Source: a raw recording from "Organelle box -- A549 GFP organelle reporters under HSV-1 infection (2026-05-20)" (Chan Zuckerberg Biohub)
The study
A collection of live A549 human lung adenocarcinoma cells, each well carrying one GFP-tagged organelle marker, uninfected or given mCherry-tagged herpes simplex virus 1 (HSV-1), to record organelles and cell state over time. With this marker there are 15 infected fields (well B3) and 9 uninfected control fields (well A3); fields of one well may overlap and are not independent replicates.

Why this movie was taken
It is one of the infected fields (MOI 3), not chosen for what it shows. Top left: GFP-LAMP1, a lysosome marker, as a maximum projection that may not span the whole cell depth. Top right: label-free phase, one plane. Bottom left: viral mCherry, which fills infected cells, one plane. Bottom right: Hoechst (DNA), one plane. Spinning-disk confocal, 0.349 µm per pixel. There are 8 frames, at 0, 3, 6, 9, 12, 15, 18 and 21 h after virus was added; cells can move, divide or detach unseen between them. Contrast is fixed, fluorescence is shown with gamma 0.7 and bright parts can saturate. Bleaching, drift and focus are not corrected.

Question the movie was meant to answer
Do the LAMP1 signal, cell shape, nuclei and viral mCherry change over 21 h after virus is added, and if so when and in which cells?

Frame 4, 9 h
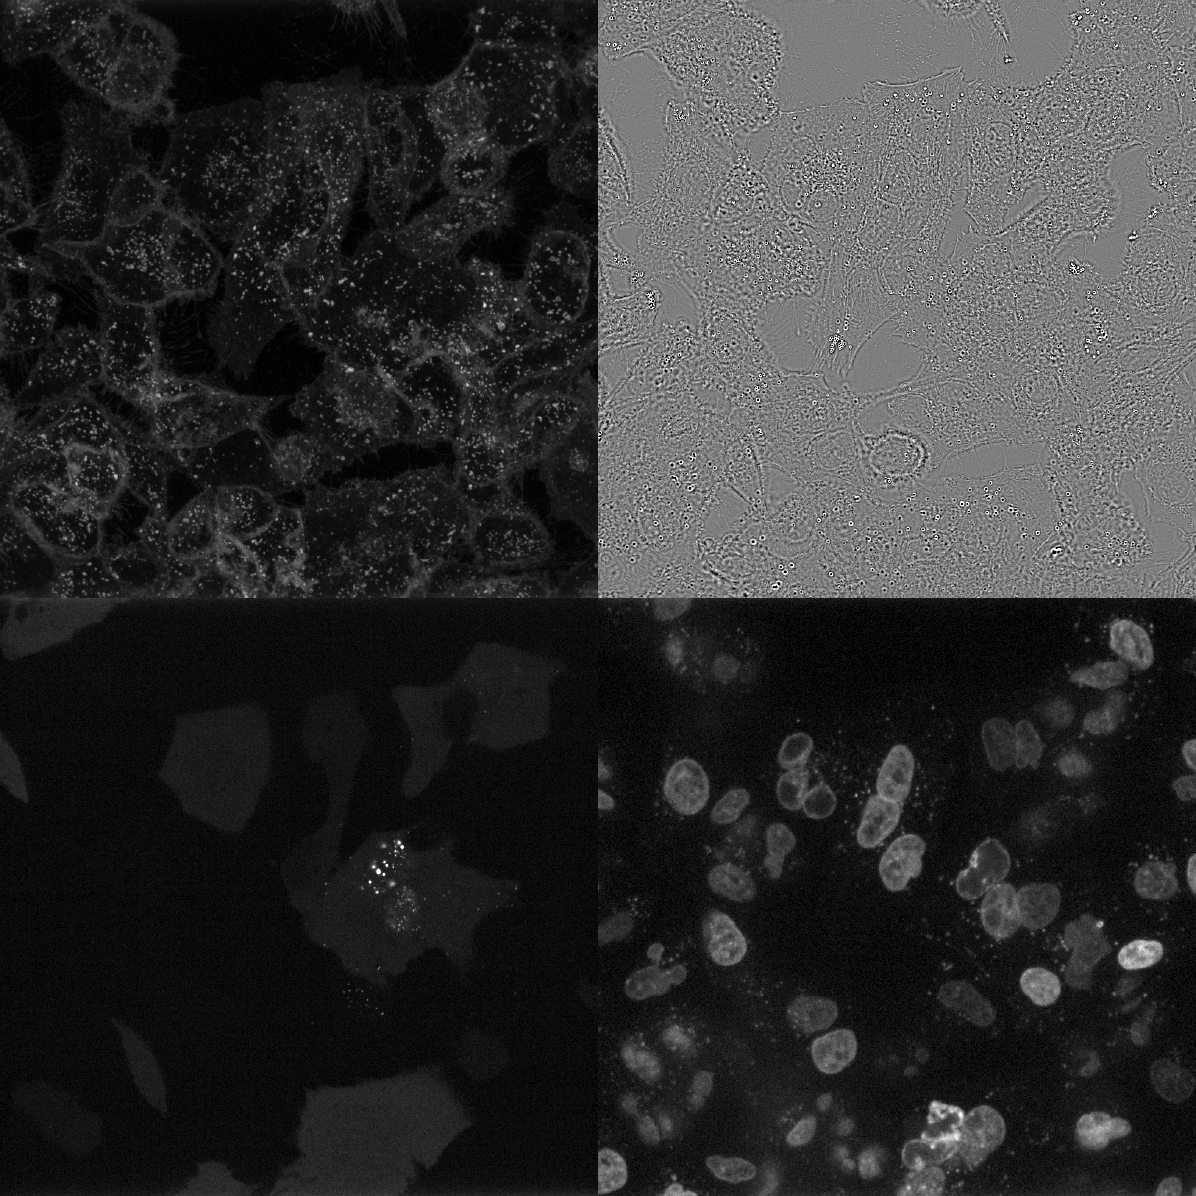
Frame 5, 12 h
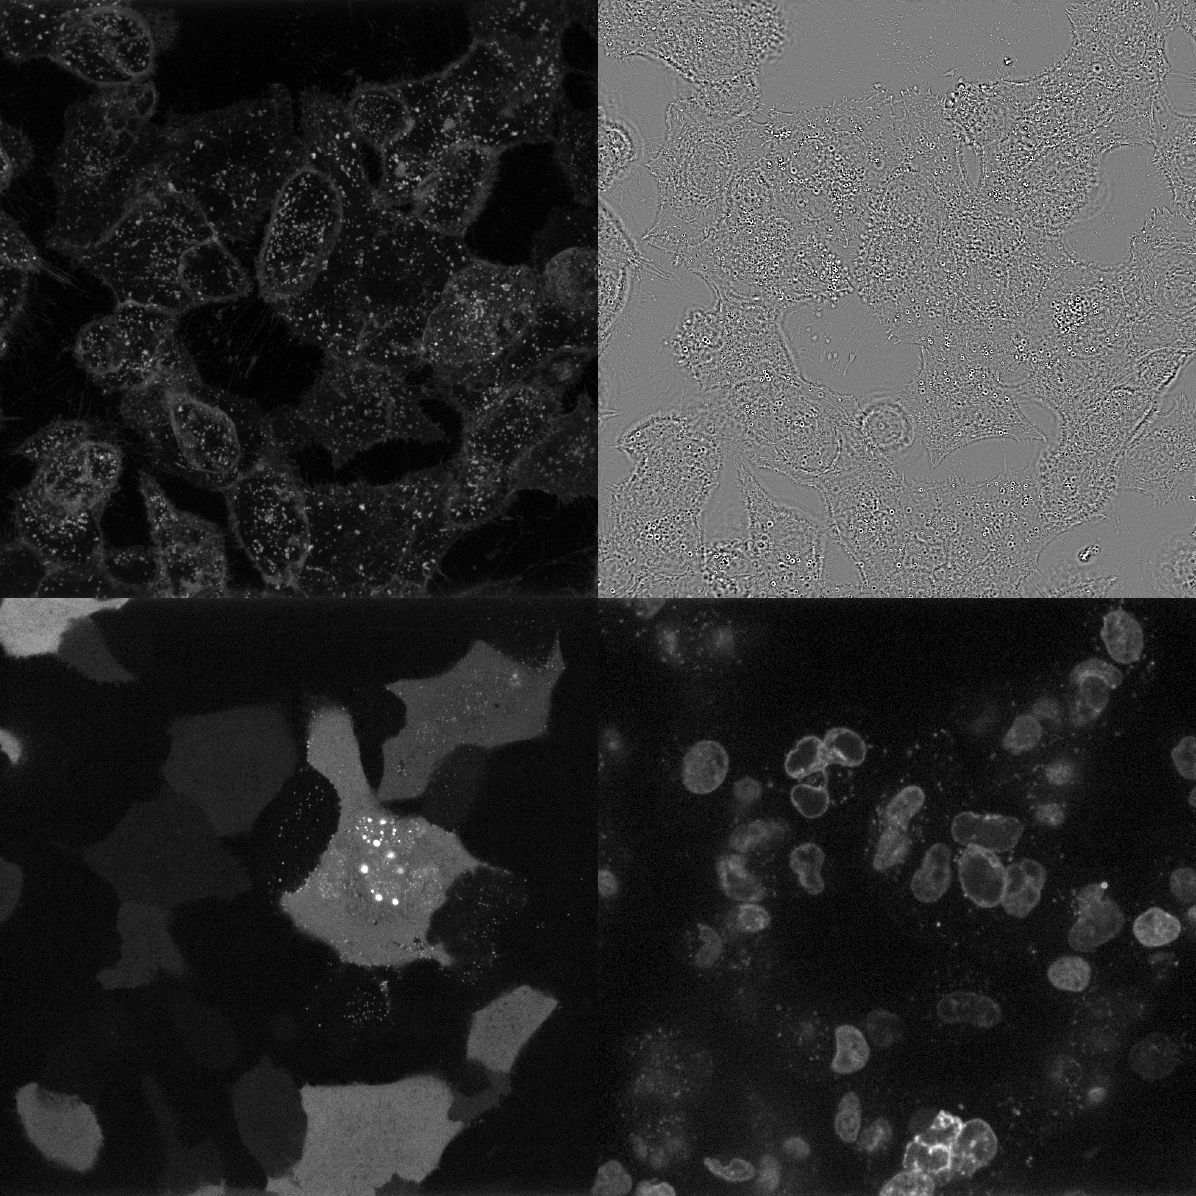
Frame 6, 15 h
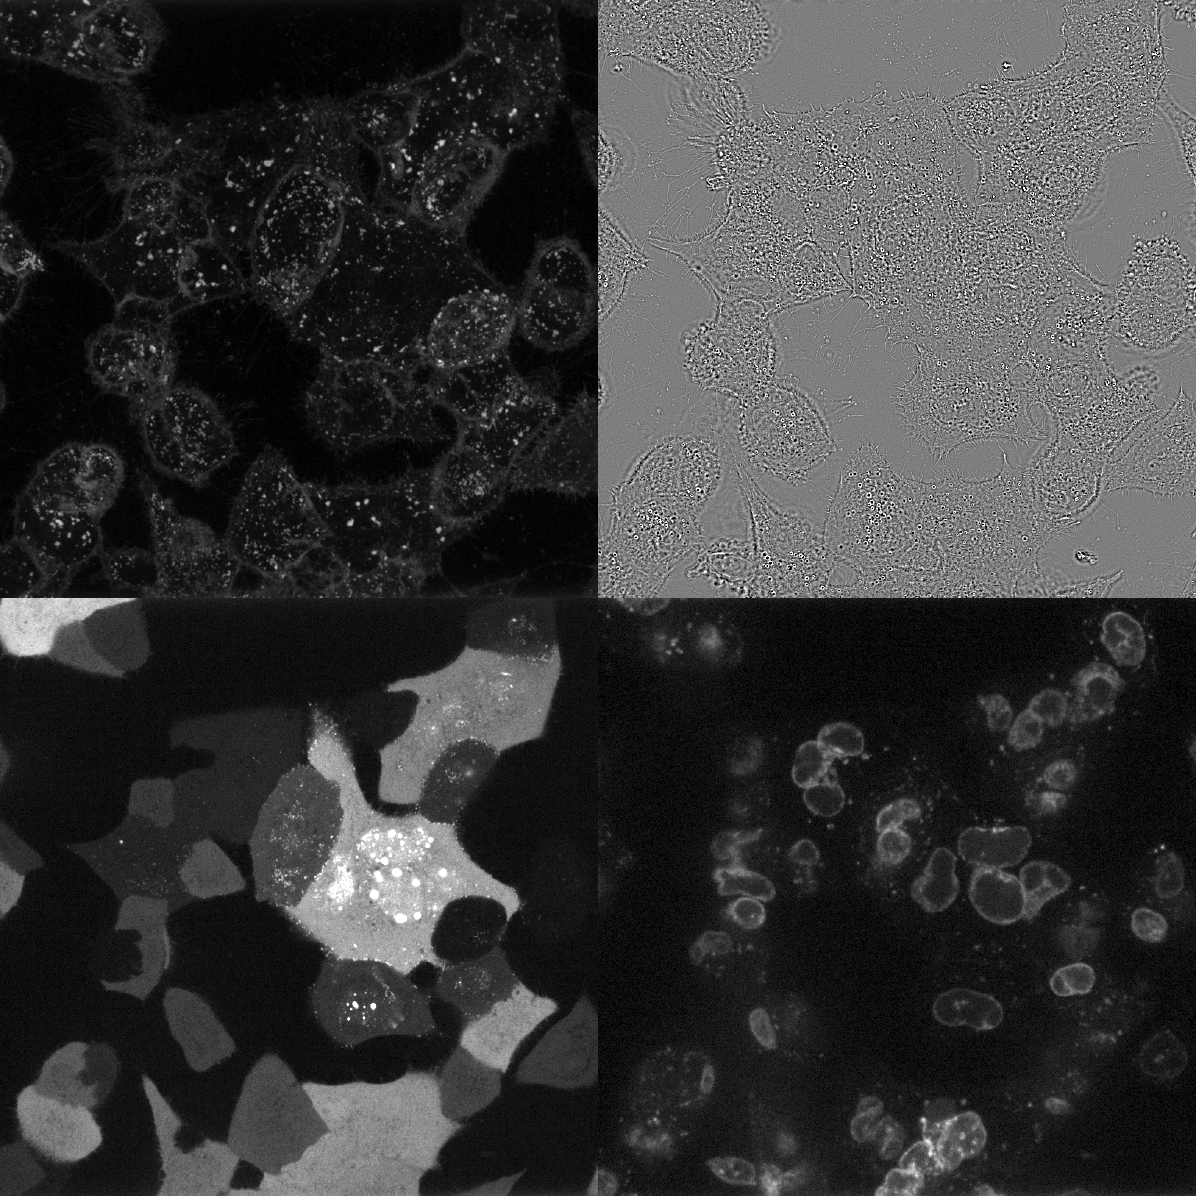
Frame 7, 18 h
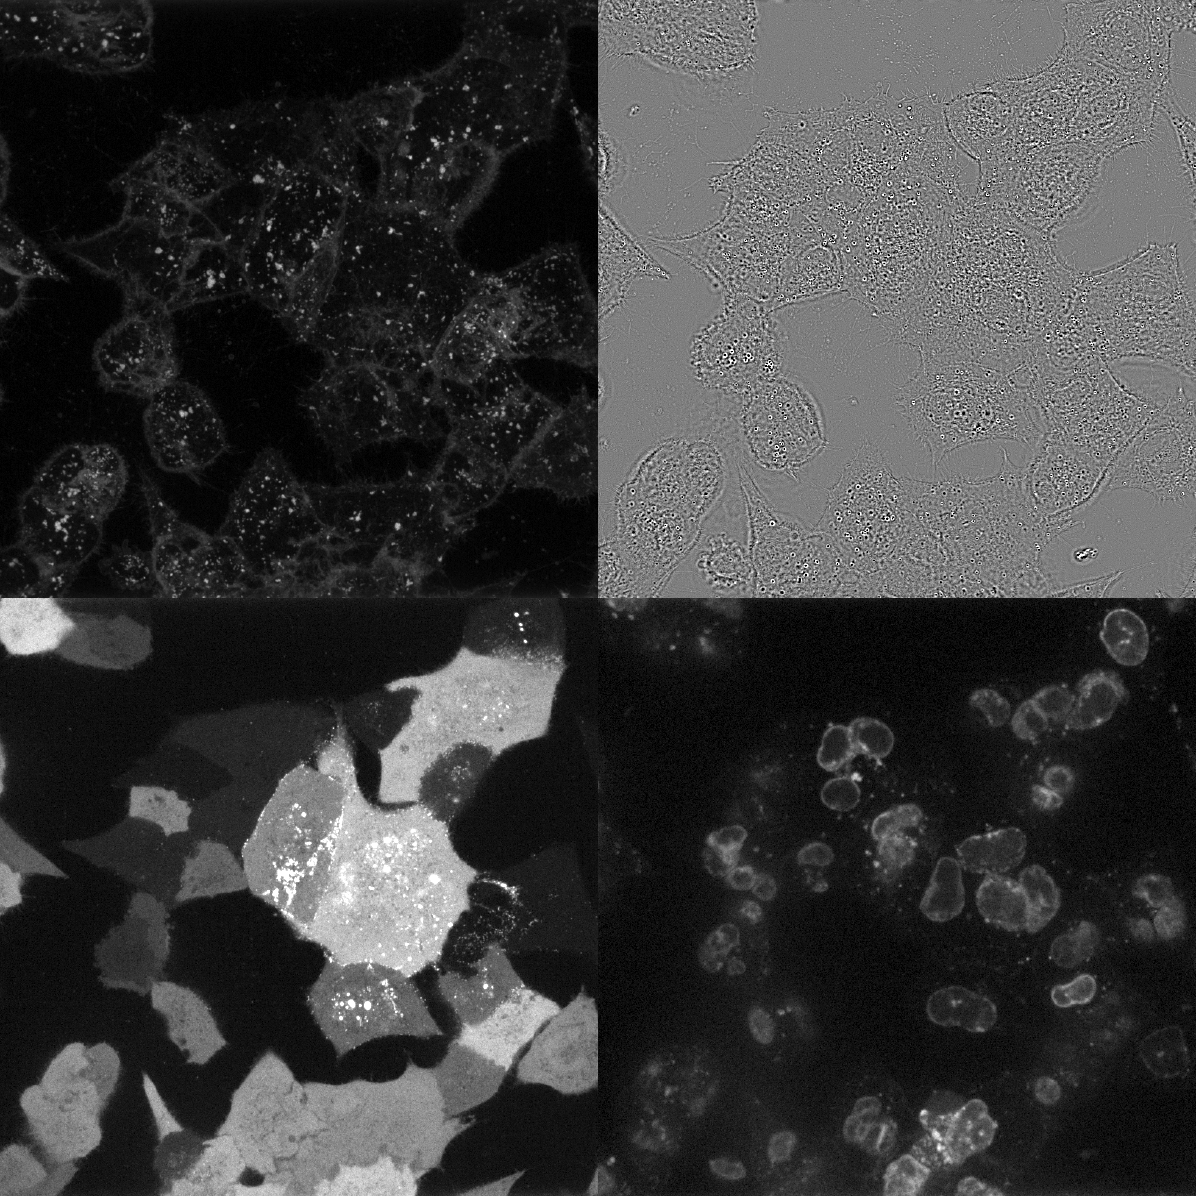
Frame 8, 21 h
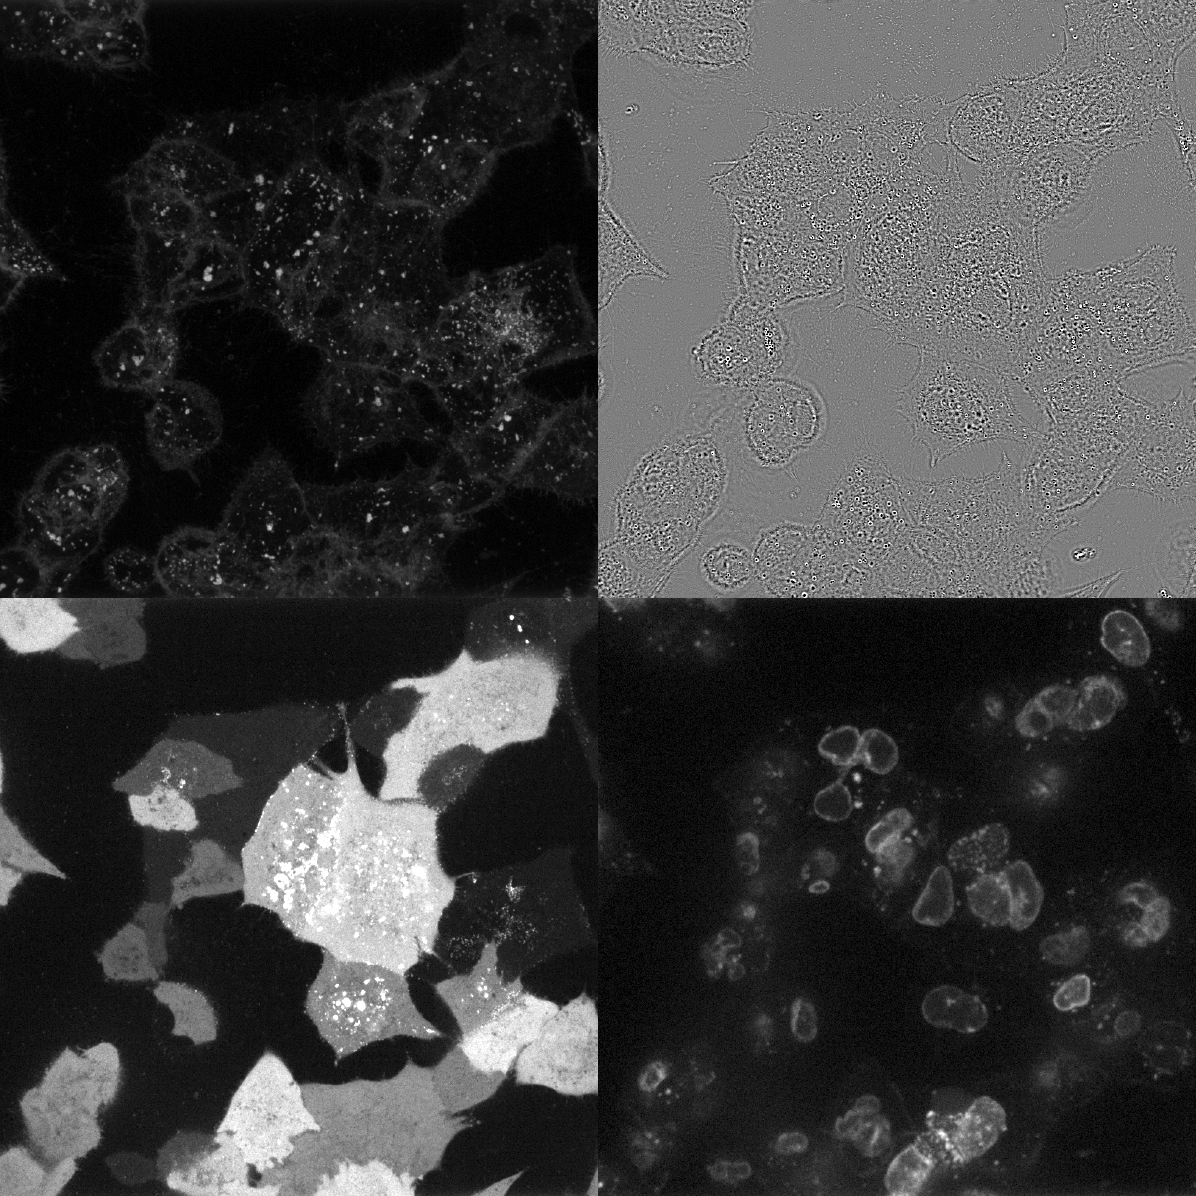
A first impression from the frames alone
Two infection phenotypes: a local patch of focus-forming cells among producers with smooth mCherry. Seen: from 9 h the central cell builds bright mCherry foci over its nuclei while its cytoplasm is still dim. By 15-21 h its left and lower neighbours have foci too, as does a dim uppermost-right cell. The large lower cell and the lower-left cells become as bright or brighter with an almost smooth signal, so focus formation does not simply follow reporter level. Most focus-forming cells lie around the first one. Known: tagged HSV-1 structural proteins can form nuclear assemblies, whereas free mCherry fills cells evenly. Inference: the patch may descend from a genetically distinct genome, such as a mixed stock, recombinant or mutated reporter, whose phenotype is passed to neighbours. Alternatives are infection stage, a local host-cell state, or nuclei lying in the imaged plane in only some cells.

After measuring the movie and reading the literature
Spotted and smooth virus-infected cells, with one local patch
In one well of herpes-infected cells, most infected cells fill evenly with the red viral marker, while a few build bright spots, and in one field tiny red particles lay on dark neighbours that later built spots too; whether this reflects two forms of the virus or one form behaving differently is untested.

What cannot be decided comes first: no reporter sequence, cloned virus, capsid stain or mCherry z-stack exists here, so the cause of the two phenotypes is untested.

The observation itself holds. In four infected fields from one well, most cells fill evenly with viral mCherry and a few carry bright foci; at 15 h, 10 of 193 mCherry-positive nuclei had three or more spots, 7 of them in the main field [14]. The central cell had 37 spots over its nuclei at 9 h with diffuse mCherry of 54 units; the large lower cell, at 63, had none then or through 21 h [22]. Its nuclei are in plane, and foci pasted into it were recovered [22]. The imaged plane still biases the counts strongly: at 12 h, 9 of 31 sharp nuclei but only 1 of 30 blurred ones in the main field were focal [35].

Focal nuclei cluster in the main field. This survives merging adjacent nuclei (p 0.0016-0.005) and restriction to sharp nuclei (p 0.02-0.04) [35]. It is not established in the three other fields, where focal cells are few [22,35].

Small particles also lie on dark neighbours of the focal cell: 51 at 12 h, 12.3 per 1000 um2, versus 0.86 near smooth cells farther away [26]. Of eight tracked dark nuclei bearing particles at 12 h, seven later had spots; of six without, none did [35]. The comparison is partly circular, because persisting particles count as spots, but the lower neighbour plainly goes from particles at background mCherry to large nuclear foci [13,22]. In field 12 the single such nucleus became smooth [35].

Several results oppose a clean split into two viruses. Six of 72 smooth nuclei at 12 h gained spots by 18 h [35]; the upper-right cell of the main field and a cell in field 7 visibly convert [36,37]. Starting at 9 h, 5 of 11 dark nuclei without particles in the main field also became focal [35]. Focal cells hold much diffuse mCherry. Non-nuclear spots at 12 h overlap LAMP1 more than expected (one of six tests), so some may be taken-up material [35].

Two readings are therefore level at about 0.4 each: a mixed stock, with one freely diffusing and one particle-incorporated reporter, or one genotype whose fusion assembles or is cleaved differently between cells and over time. The second is well precedented: tagged VP26 gives aggregates in only some nuclei, and tagged particles reach neighbouring nuclei [31]. Reporter loss and single-genome local spread are also published [27,28].

The record says only that mCherry fills cells [6], and no paper was found [21]. What remains new is the coexistence of both appearances in one nominally single-reporter infection, with one local patch. It is chiefly a caution about what this channel reports. Imaging clones from focal and smooth plaques would settle it.

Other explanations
(a) One genotype with variable assembly, cleavage or stage, about 0.4, equal to the lead. For: smooth-to-focal conversion [35-37]; one tagged-VP26 clone gave prominent aggregates in 25% of nuclei at 6 h and 70% at 10 h, and particles of another construct reached neighbouring nuclei [31]; an early productive cell alone could seed a cluster. Against: large lower cell, 0 spots for 12 h at equal or higher level [22]; lower and left neighbours show particles before diffuse mCherry [22]. (b) Local host-cell state, about 0.07. For: clustering. Against: one abutting smooth cell [33] and the particles. (c) Imaging plane as main cause, about 0.05. It clearly biases the counts (9/31 sharp vs 1/30 blurred [35]) but cannot explain the two in-plane smooth examples or clustering among sharp nuclei (p 0.02-0.04 [35]). (d) Endolysosomal uptake, debris or other, about 0.08: LAMP1 enrichment of non-nuclear spots at 12 h [35] and irregular foci beside a shrinking cell in field 14 [34]; it does not explain foci within nuclear outlines [12,34].

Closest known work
Nearest: PMC3432071 (opened, passages [19,31]): tagged VP26 in HSV-1 gives single capsids, grainy nuclei or nuclear aggregates, varying with tag, cell type and time within a clone; tagged particles spread from transfected to neighbouring cells and nuclei. Same: nuclear foci and particles in neighbours. Left as new: only the coexistence with smooth-filled cells in one nominally single-reporter infection, seen live, with a local patch in one field. PMC4664988 (opened, passages [23,27]): review; assemblons as dead-end aggregates, selection for reversions, deletions and compensatory mutations, single-colour plaques from mixed PRV. PMC5977213 (opened, passages [28]): two-colour HSV-1, most plaques from one genome, about 1.5% mixed, often sectored; genotypes known there, unknown here. PMC9431706, PMC4810564, PMC9241892, PMC6570482, PMC10374626: abstracts only, not opened (genomes per cell, superinfection exclusion, single-cell heterogeneity).

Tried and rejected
Plane as sole cause: rejected for two smooth examples [22], but kept as a strong count bias [35]. Detection failure on bright cytoplasm at 12-18 h: rejected for one smooth cell [22]; at 15-21 h large foci are undercounted in the brightest cells, where up to 0.8% of pixels saturate [12,22,33]. Lysosomal mCherry: not the source of nuclear foci, not excluded for non-nuclear spots [35]. My earlier claim that smooth cells do not convert was wrong and is withdrawn [35-37]. Labelled incoming virions at 0 h: 20-37 spots versus 11-15 in controls, inconclusive [18]. Automatic focal/smooth regions failed for field 7's edge cell [18]; judged by eye [34]. Field overlap: strip match 0.54-0.68, but a 0-to-3 h self match was only 0.61, so inconclusive [26]. Data form: mCherry and Hoechst are single planes, so projection cannot create the nuclear foci, though plane selection can hide them; LAMP1 is a projection, so its overlap is weak evidence. Gamma was undone; no averaging over time; 3 h gaps allow missed cell moves or swaps. Only 4 of 15 infected fields were sampled.

